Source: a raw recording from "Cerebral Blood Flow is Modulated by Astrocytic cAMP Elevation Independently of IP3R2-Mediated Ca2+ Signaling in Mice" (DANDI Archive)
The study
Astrocytes wrap the brain's blood vessels. The authors ask whether a rise in astrocyte cAMP changes vessel diameter, and whether this needs calcium release through the IP3 receptor type 2. bPAC, a bacterial enzyme that makes cAMP under blue light, was expressed in mouse cortical astrocytes by AAV.

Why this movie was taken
It is one of many recordings of astrocyte cAMP, in bPAC mice and control mice, around a light pulse; it was not chosen for what it shows. An awake male C57BL/6j bPAC mouse, 11 weeks, is filmed over somatosensory cortex from above with a one-photon macroscope. Left: Pink Flamindo fluorescence in astrocytes (brighter when cAMP rises); vessels are dark, single cells are not resolved. Right: smoothed change from the first 18 s (mid-grey none, white brighter, black dimmer; ±15.6%). Blue light is on from 18.9 to 19.9 s; the even flash then is light leaking into the camera. The clip is an excerpt, 0 to 119.2 s, 150 frames about 0.8 s apart, each averaging 4 raw frames. Motion and bleaching are uncorrected; blood volume, movement and bleaching also change brightness. Scale not recorded; the view may be rotated or mirrored.

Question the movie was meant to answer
Does the astrocyte cAMP signal change after the blue-light pulse, and if so when, where and for how long?

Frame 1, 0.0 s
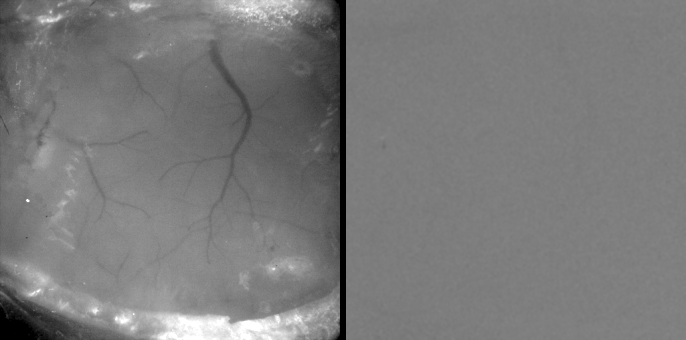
Astrocytes in the somatosensory cortex of this awake mouse form a near-continuous sheet of fine processes, and their endfeet wrap the vessels that run over and dive into the tissue. In these cells cAMP is normally made by adenylyl cyclases downstream of receptors such as those for noradrenaline, and is broken down by phosphodiesterases, so its level reflects the balance of the two. The AAV-delivered bPAC adds a second source that bypasses receptors: blue light should drive it to turn ATP into cAMP inside the astrocytes. Pink Flamindo then reports the level, pooled over many cells and some depth. Blood shows up by absorbing light, so a branching surface vessel and its finer tributaries stand dark against the diffuse astrocyte fluorescence; whether they are arteries or veins cannot be told here.

The tissue is now at rest, about 19 s before the pulse. The change map is almost uniformly mid-grey, so astrocyte cAMP sits close to its pre-stimulus average, with no local hot spot across the cortex or along the vessels. The map shows change only, so it cannot tell whether bPAC already leaks some cAMP in the dark, and uneven raw brightness probably reflects expression, illumination and the window edge.

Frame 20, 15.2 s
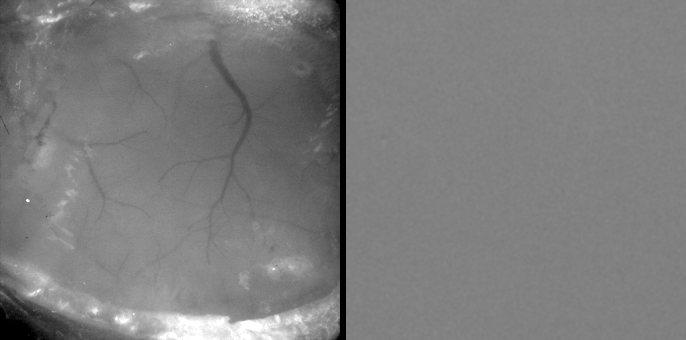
Astrocyte cAMP did not visibly change over these 15 s: the map stays close to its baseline grey across the cortex, apart from faint whole-field flicker that shows no trend, and no patch or vessel border brightens or dims in a sustained way. Production by the cells' own cyclases and breakdown by phosphodiesterases are therefore probably in balance, with any dark bPAC activity part of that steady level. In other awake-mouse work, arousal or locomotion releases noradrenaline, which can shift astrocyte signalling across wide areas of cortex; nothing of that size appears here, although small or single-cell events would be lost in the pooled signal. The surface vessels keep the same apparent course and width.

Because this period falls within the 18 s used as the reference, the map is expected to sit near zero on average, but the lack of drift within it also suggests that bleaching is slow. A sustained change after the pulse should stand out against this quiet baseline.

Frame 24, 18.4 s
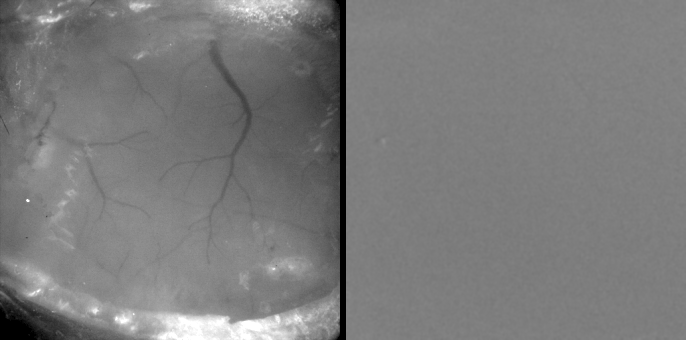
Astrocyte cAMP still did not visibly change in these last seconds before the pulse. The change map stays near mid-grey across the cortex, and its faint shifts are no larger than the flicker between neighbouring frames. The main surface vessel and its branches keep their apparent width, so there is no sign of a large spontaneous dilation or constriction, though small calibre changes would be missed at this resolution. A tiny spot near the vessel at the left margin, and a barely visible trace along the main vessel, lie at sharp brightness edges and more probably reflect slight brain movement than local cAMP.

The astrocytes therefore enter the stimulus from a steady state, with no rise already under way. bPAC has not yet been driven by the light pulse, so any sustained brightening that outlasts the flash would fit light-triggered cAMP production better than continuation of a spontaneous trend.

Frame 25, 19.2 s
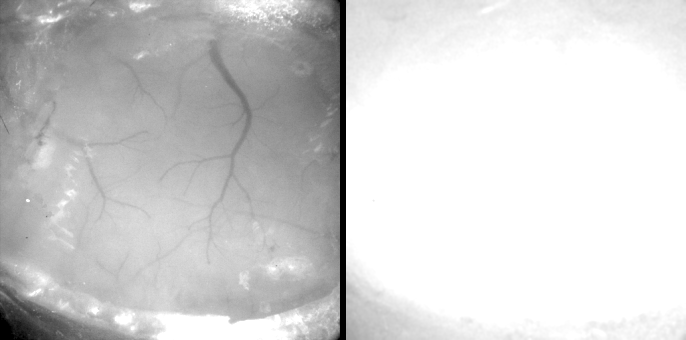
The blue pulse is now reaching the cortex, so bPAC in the astrocytes should be switching on. In other work, blue light absorbed by its flavin activates the cyclase in well under a second, and it stays active for many seconds in the dark afterwards. Astrocyte cAMP is therefore probably starting to climb, but this frame cannot show it: the map saturates across nearly the whole cortex at once, less so at the margins, as expected from light leaking into the camera.

Fine surface vessels stand out more because haemoglobin absorbs blue light strongly. The main vessel keeps its course and apparent width, so there is no sign of dilation.

The first frames after the flash will show whether a rise remains. Red sensors of Pink Flamindo's type can themselves brighten briefly after blue light, so a lasting or growing signal would be better evidence for cAMP.

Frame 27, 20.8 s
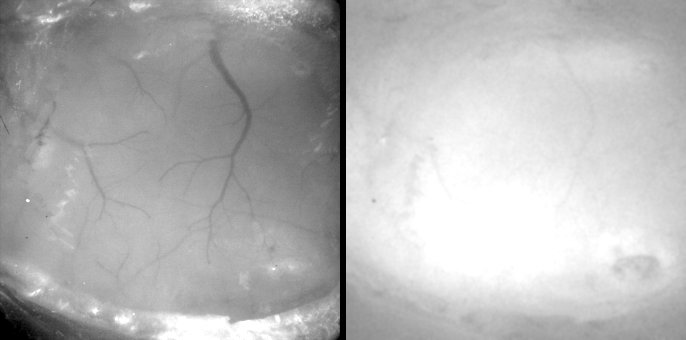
With the blue light now off for almost a second, the astrocytes still carry a signal about 14% above baseline in the central cortex, so leakage into the camera no longer explains it. A control mouse given the same pulse is back within about 0.5% of baseline by this time, so most of this excess probably reports cAMP already made by bPAC. Such speed is plausible: in neurons, cAMP-gated currents peak about 1 s after a flash on bPAC (PMC8522238).

The steep part of the fall, from about 18% at 20.0 s to 14% now, probably has another source. The control drops by the same 4 points, which fits the last of the leak or the sub-second blue-light brightening known in other mApple-based sensors (PMC11095934), the family Pink Flamindo belongs to.

The excess is strongest over one side of the lower cortex, where the map still saturates, and fades toward the window margins. This uneven pattern could reflect the light's reach or bPAC and sensor expression. The main vessel brightens less than the surrounding tissue, as expected where blood covers the astrocytes, and it shows no clear change in width.

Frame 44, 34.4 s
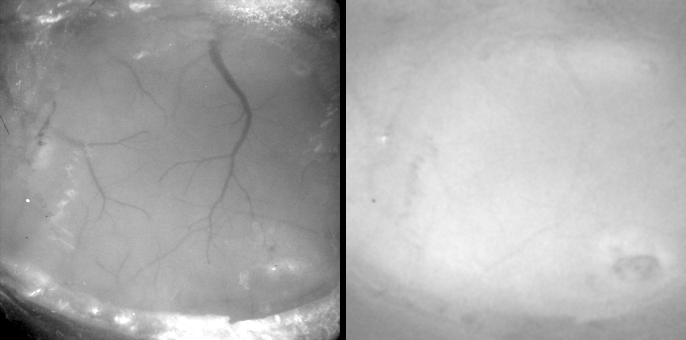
The astrocytes now hold a lasting signal about 14 s after the light went off, which fits cAMP held above baseline by bPAC. The signal settles at about 12.5% over the central cortex by 22.4 s and stays there until about 32 s, then slips to about 11% at 34.4 s. In neurons, the cAMP signal after a flash on bPAC takes about 10 s to fall by half (PMC8522238), so continued synthesis probably offsets much of the phosphodiesterase breakdown here. A control mouse shows no such plateau, so slow recovery of the sensor from blue light is an unlikely cause.

The small early loss, from about 14% at 20.8 s to 12.5%, comes as the surface vessels darken. Their contrast against the tissue stands roughly 20% above its resting value at 21.6 to 24 s, on vessels running in different directions, and then relaxes. Some of this follows from the brighter tissue around them, but the brief excess suggests more blood absorbing light for a few seconds. The vessels neither widen nor shift measurably, so the cause is open.

The rise remains broad, strongest in the same lower cortex and weaker near the margins, with no spreading front.

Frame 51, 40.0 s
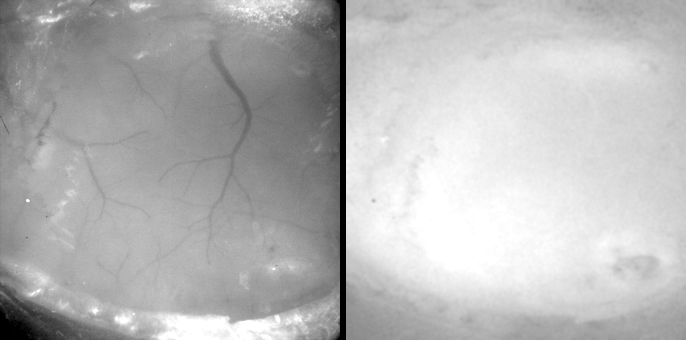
Astrocyte cAMP probably remains on its plateau about 20 s after the blue light went off, although the sensor signal edges up over these seconds. From about 11% at 34.4 s it returns to roughly 12% by 36 to 38 s, the level it held earlier, then steps to about 13.5% at 40.0 s, when the map saturates over a small part of the same lower cortex.

This rise is weak evidence for new cAMP. The window margins, where the response is weaker, climb by a similar amount, and the surface vessels lose about 10% of their contrast over the same interval, so less blood absorbing light, or a small movement, probably accounts for much of it. Arousal-driven noradrenaline is a less likely cause: in other awake mice astrocyte cAMP rose with prolonged vigilance and only rarely with a brief startle (PMC6981284).

The bright region grows in place rather than travelling as a front, as expected if many astrocytes hold raised cAMP in parallel where expression or light was strongest. The main vessel shows no clear width change.

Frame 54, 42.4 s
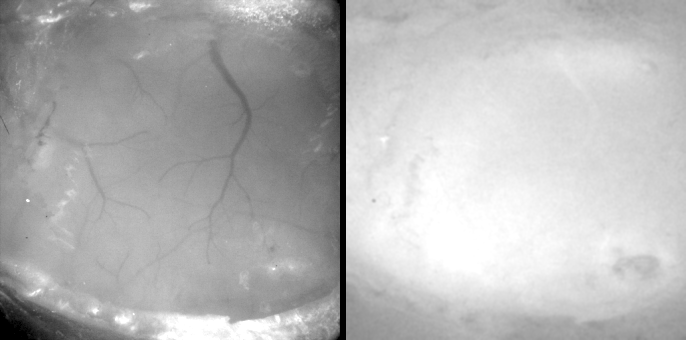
Astrocyte cAMP probably remains elevated about 22 s after the pulse, with no further rise in this interval. The sensor signal drops across the cortex and margins at 40.8 and 41.6 s, by up to 2 points in all, then returns at 42.4 s to about the level and pattern seen at 40.0 s. Such a simultaneous dip and recovery is too fast and uniform to suggest real cAMP turnover. A slight shift of the branches at 40.8 to 41.6 s points to a small brain movement, and illumination flicker may add to it.

Even in the dips the cortex stays well above its pre-pulse level, strongest in the same lower region, which fits continued bPAC synthesis roughly matching breakdown.

A faint bright trace now follows the upper main vessel. Contrast has fallen to just below its resting value on average across the vessels measured, which run in different directions, so less blood absorbing light fits better than a sideways shift alone. The main vessel's width does not measurably change, so this is not evidence of constriction.

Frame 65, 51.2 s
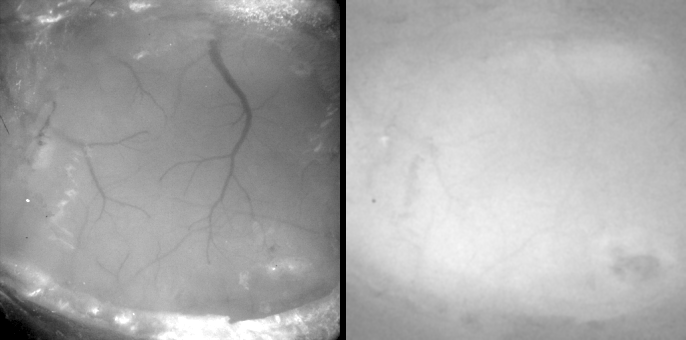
Astrocyte cAMP is probably starting to fall, though about 31 s after the pulse it still seems well above its resting level. The sensor signal in the central cortex sits near 12.5% at 44 s, dips and partly recovers, then drops to about 11% by 50 to 51 s, below the lowest point of the preceding plateau. It stays highest in the same lower cortex and fades in place, without a retreating front. The simplest reading is that bPAC is relaxing to its dark state, so phosphodiesterases begin to outpace synthesis and the plateau of some 20 s is ending.

Blood probably explains part of the dimming. The bright trace along the upper main vessel is gone by 43.2 s, and vessel contrast climbs from just below its resting value at 42.4 s to about 10% above it at 46.4 s and again near 51 s, when thin dark traces appear along fine surface branches. Vessels of different directions change together, so a passing increase in blood is a better explanation than a sideways movement. The margins dim too, so bleaching or illumination could contribute. No vessel shows a clear width change.

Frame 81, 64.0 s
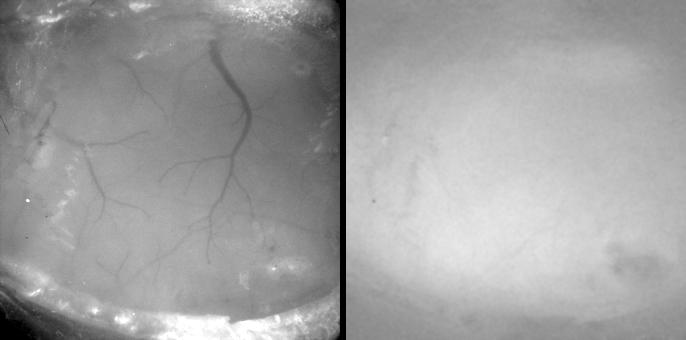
Astrocyte cAMP is probably still falling slowly, yet about 44 s after the pulse it appears well above rest. The central signal sinks from about 11% at 51.2 s to just under 10% at 64.0 s, and most of the rise remains in the same lower cortex. The decline occurs in place, consistent with phosphodiesterases slightly outpacing synthesis in many astrocytes at once as bPAC relaxes. Slow unbinding of cAMP from the sensor is unlikely to set a pace of tens of seconds.

The tissue is not fading evenly. A patch just inside the lower window edge, which responded weakly, loses about 30% of its remaining signal against about 15% in adjacent cortex. Its rim, which had risen as much as its neighbours, now fades with it, so the weak area is growing. Paler tissue overlies this patch, so bleaching there, less cAMP or faster breakdown could each be responsible. The bright tissue at the window edge still shows much less change than the cortex, so illumination alone cannot explain the signal.

Dark traces along fine vessels weaken by 60.0 s, return on one branch at 61.6 s and fade again, so they do not show lasting dilation. No vessel clearly changes width.

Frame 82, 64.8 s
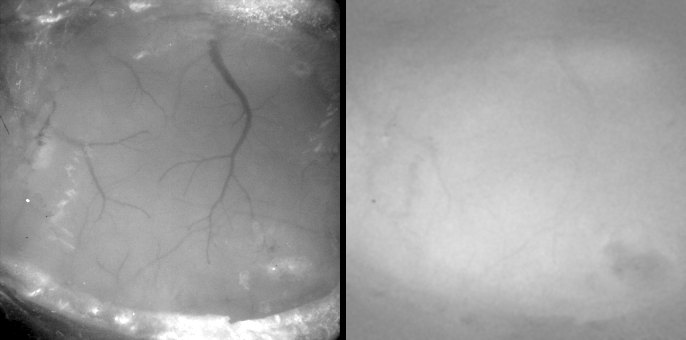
Astrocyte cAMP probably did not change much in this 0.8 s step, about 45 s after the pulse, although the sensor signal drops by about 1 point across the cortex. That is larger than the usual change between neighbouring frames, but smaller than the swings near 40 s, and the window margins fall by the same amount. A loss so sudden and so widely shared says little about cAMP turnover, which has been playing out over tens of seconds. The signal stays well above rest, strongest in the same lower region.

Blood is the likelier cause. Thin dark traces return along the branch on the left, a fine branch in the lower cortex and, faintly, the upper main vessel, as vessel contrast rises by about 6% on average. Appearing at once on vessels that run in different directions, with no measurable shift of the tissue, they fit a brief rise in blood volume better than a movement. Similar traces have come and gone before and no vessel visibly widens, so this is not yet evidence of dilation.

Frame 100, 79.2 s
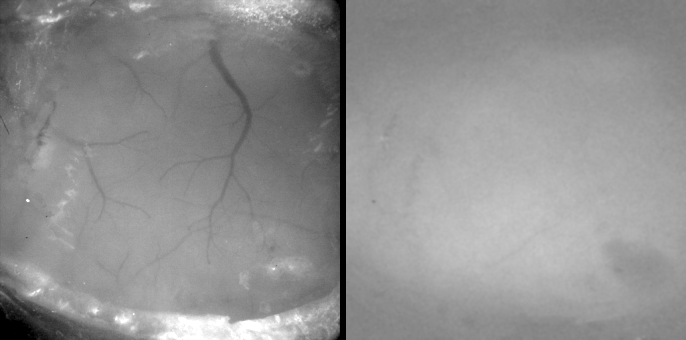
Astrocyte cAMP is probably still falling, but about 59 s after the pulse it remains above rest across most of the cortex. The central signal sinks from about 8.5% at 64.8 s to 6% at 79.2 s, roughly half its plateau. The cAMP signal driven by bPAC halves in about 10 s in neurons (PMC8522238), so most of the enzyme should be dark by now and cAMP breakdown probably sets much of the pace. PKA, which cAMP activates, stimulates long forms of phosphodiesterase 4 in other cells (PMC4346272) and may help here.

The lower cortex stays brightest, but its two sides are evening out: the side that responded most loses about a third of its signal, the other about a quarter, and they end level. The weakly responding patch inside the lower window edge has become a wider area with a sharper edge, as its rim keeps fading faster than the cortex beside it. The upper margin also dims. A control mouse lost less than 1 point by the same time, so bleaching of that size would be a minor part of the fall.

The dark trace on the left branch fades by 70.4 s, returns faintly at 72.0 s and weakens again, which argues against lasting dilation there; no vessel clearly changes width.

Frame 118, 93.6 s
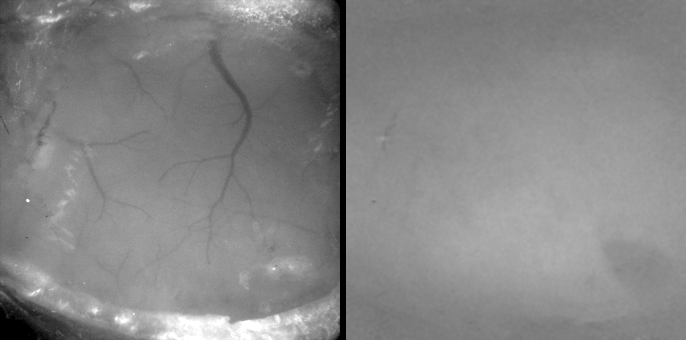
Astrocyte cAMP is probably approaching its resting level, although about 74 s after the pulse a modest rise still remains across the lower and central cortex. The central signal declines from about 6 to 3% between 79.2 and 93.6 s, with no second rise or moving front. By this time lit bPAC should be largely inactive, so phosphodiesterases are probably clearing the remaining cAMP against only the cells' own basal synthesis.

The place where the signal lasts longest is no longer the place where it was highest. The lower cortex on the left, which responded most, has fallen below the lower cortex nearer the main vessel, and the left side, once brighter than the right, is now dimmer than it. Unequal starting levels of signal cannot produce this crossing, so the regions must return at different rates. Astrocytes in the persisting region may clear cAMP more slowly or hold more of it behind a weaker sensor signal, or uneven bleaching may contribute.

The upper cortex is near baseline. The weakly responding patch is now a broad, sharp-edged area close to mid-grey, matching the paler tissue that overlies it.

Faint dark traces along the left and lower branches come and go without visible widening, so they show no sustained vessel response.

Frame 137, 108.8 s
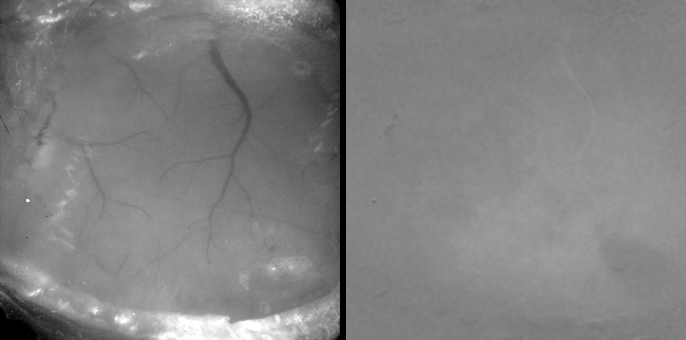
Astrocyte cAMP is probably almost back at rest: about 89 s after the pulse, only a small rise remains, about 2 to 3% in the lower cortex nearer the main vessel and on the right, not where the response was strongest. The central signal sinks from about 3% to 1.3% by 104 s, then changes little beyond flicker, while the upper and left cortex sit near baseline. This slowing fits phosphodiesterases clearing the last of the excess cAMP. Shared bleaching could still hide a remainder, so full recovery is not proven.

The residual signal is no longer smooth. From about 97 s dimmer patches break it up, and they stay in place through 108.8 s. Another recording from this mouse ends with nearly the same pattern, so they are anchored in the tissue rather than a passing blood-volume change. Local differences in bPAC or sensor expression, or in cAMP clearance, could produce them, as could uneven bleaching.

A thin bright trace appears along the main vessel at 108.0 s, fainter on the left branch, and persists at 108.8 s. Vessel contrast falls together on branches of different directions without narrowing, so less blood in them is likelier than a sideways shift or constriction.

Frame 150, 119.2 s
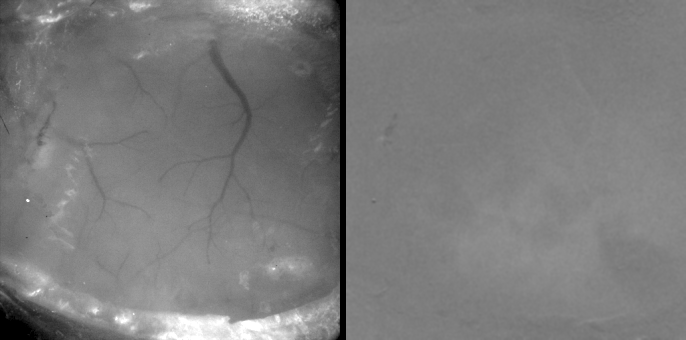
Astrocyte cAMP is probably at or close to rest about 99 s after the pulse. The sensor signal sinks only slightly from 108.8 to 119.2 s, leaving about 1% in the lower cortex nearer the main vessel. The weakly responding patch now sits at or slightly below baseline, and a control mouse is 1 to 2% below its own baseline by this time, so bleaching probably exaggerates the recovery.

The dimmer patches persist in place, as expected if astrocyte expression or clearance differs locally.

The bright trace on the main vessel, with a fainter one on the left branch, is clear at 110.4 to 111.2 s, vanishes by 112.0 s and returns from about 114 s, peaking near 117 s. The vessels do not narrow, and similar swings of vessel contrast occur in the control, so these traces fit fluctuating blood volume better than lasting constriction.

Overall, the astrocytes show a broad, in-place rise that is already present within a second of light-off, holds a plateau for roughly 20 s, halves by about 60 s after the pulse and fades by about 100 s. This fits bPAC-made cAMP cleared by phosphodiesterases. The control shows no such rise, and two other bPAC mice do, which supports bPAC as its source, though a single control cannot settle it.

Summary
Astrocyte cAMP reflects synthesis by cyclases and breakdown by phosphodiesterases; bPAC adds a light-driven source that bypasses receptors. The pooled Pink Flamindo signal was steady until 18.4 s, so astrocytes entered the pulse with no visible rise under way. Light leakage dominated at 19.2 s. At 20.8 s, with the light off, the central cortex stood about 14% above baseline, while a control mouse was already back within 0.5%. The signal then held a plateau of about 11 to 13.5% from 22 to 45 s, strongest in the lower cortex. A bump at 40 to 42 s came with paler vessels and brighter margins, so blood or movement probably caused much of it. The signal halved by about 79 s and was near baseline by 104 to 119.2 s. Persistent bPAC synthesis, followed by phosphodiesterase clearance as bPAC switched off, would explain this course. No vessel measurably changed width, though small changes would be missed; vessel darkness did fluctuate.

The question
Yes, the sensor signal changes after the pulse: it is present within a second of light-off, holds for over 20 s, halves about 60 s after the light and returns almost to baseline by about 85 to 100 s. The rise is broad, strongest at first in the lower cortex on the left and weaker toward the margins, with no travelling front; the last of it lingers in the lower cortex nearer the main vessel. Compare 18.4 s with 34.4, 79.2, 93.6 and 119.2 s. Leakage still hides the exact onset, and bleaching may make recovery look too complete. A bPAC-driven cAMP rise is the likeliest cause: one control mouse showed no lasting rise, whereas a second recording of this mouse and two other bPAC mice did. One control cannot prove it.

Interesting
1. The signal lasts longest in a different place from where it was highest: left and lower-left cortex start brighter but end dimmer than the right and the lower cortex nearer the main vessel. Phosphodiesterase activity may differ, or more cAMP may sit behind a weaker sensor signal; uneven bleaching could also contribute. I am confident of the crossing, not its cause. Graded light doses, phosphodiesterase inhibition and bleaching controls would test this.

2. A patch inside the lower window edge responds weakly, and its rim, which first rises as much as neighbouring cortex, then fades faster, until a sharp-edged area matches the paler tissue lying over it. Overlying autofluorescent tissue may dilute and bleach the signal, or its astrocytes may express less bPAC or sensor. I am confident of the pattern, not the reason. Histology for both proteins and astrocyte reactivity would distinguish these.

3. From about 97 s, dimmer patches persist in the lower cortex, and almost the same pattern ends another recording of this mouse. They are therefore probably fixed in the tissue, through local expression, clearance or bleaching, rather than passing changes in blood. Two-photon imaging of the same cells with phosphodiesterase inhibition could separate these.

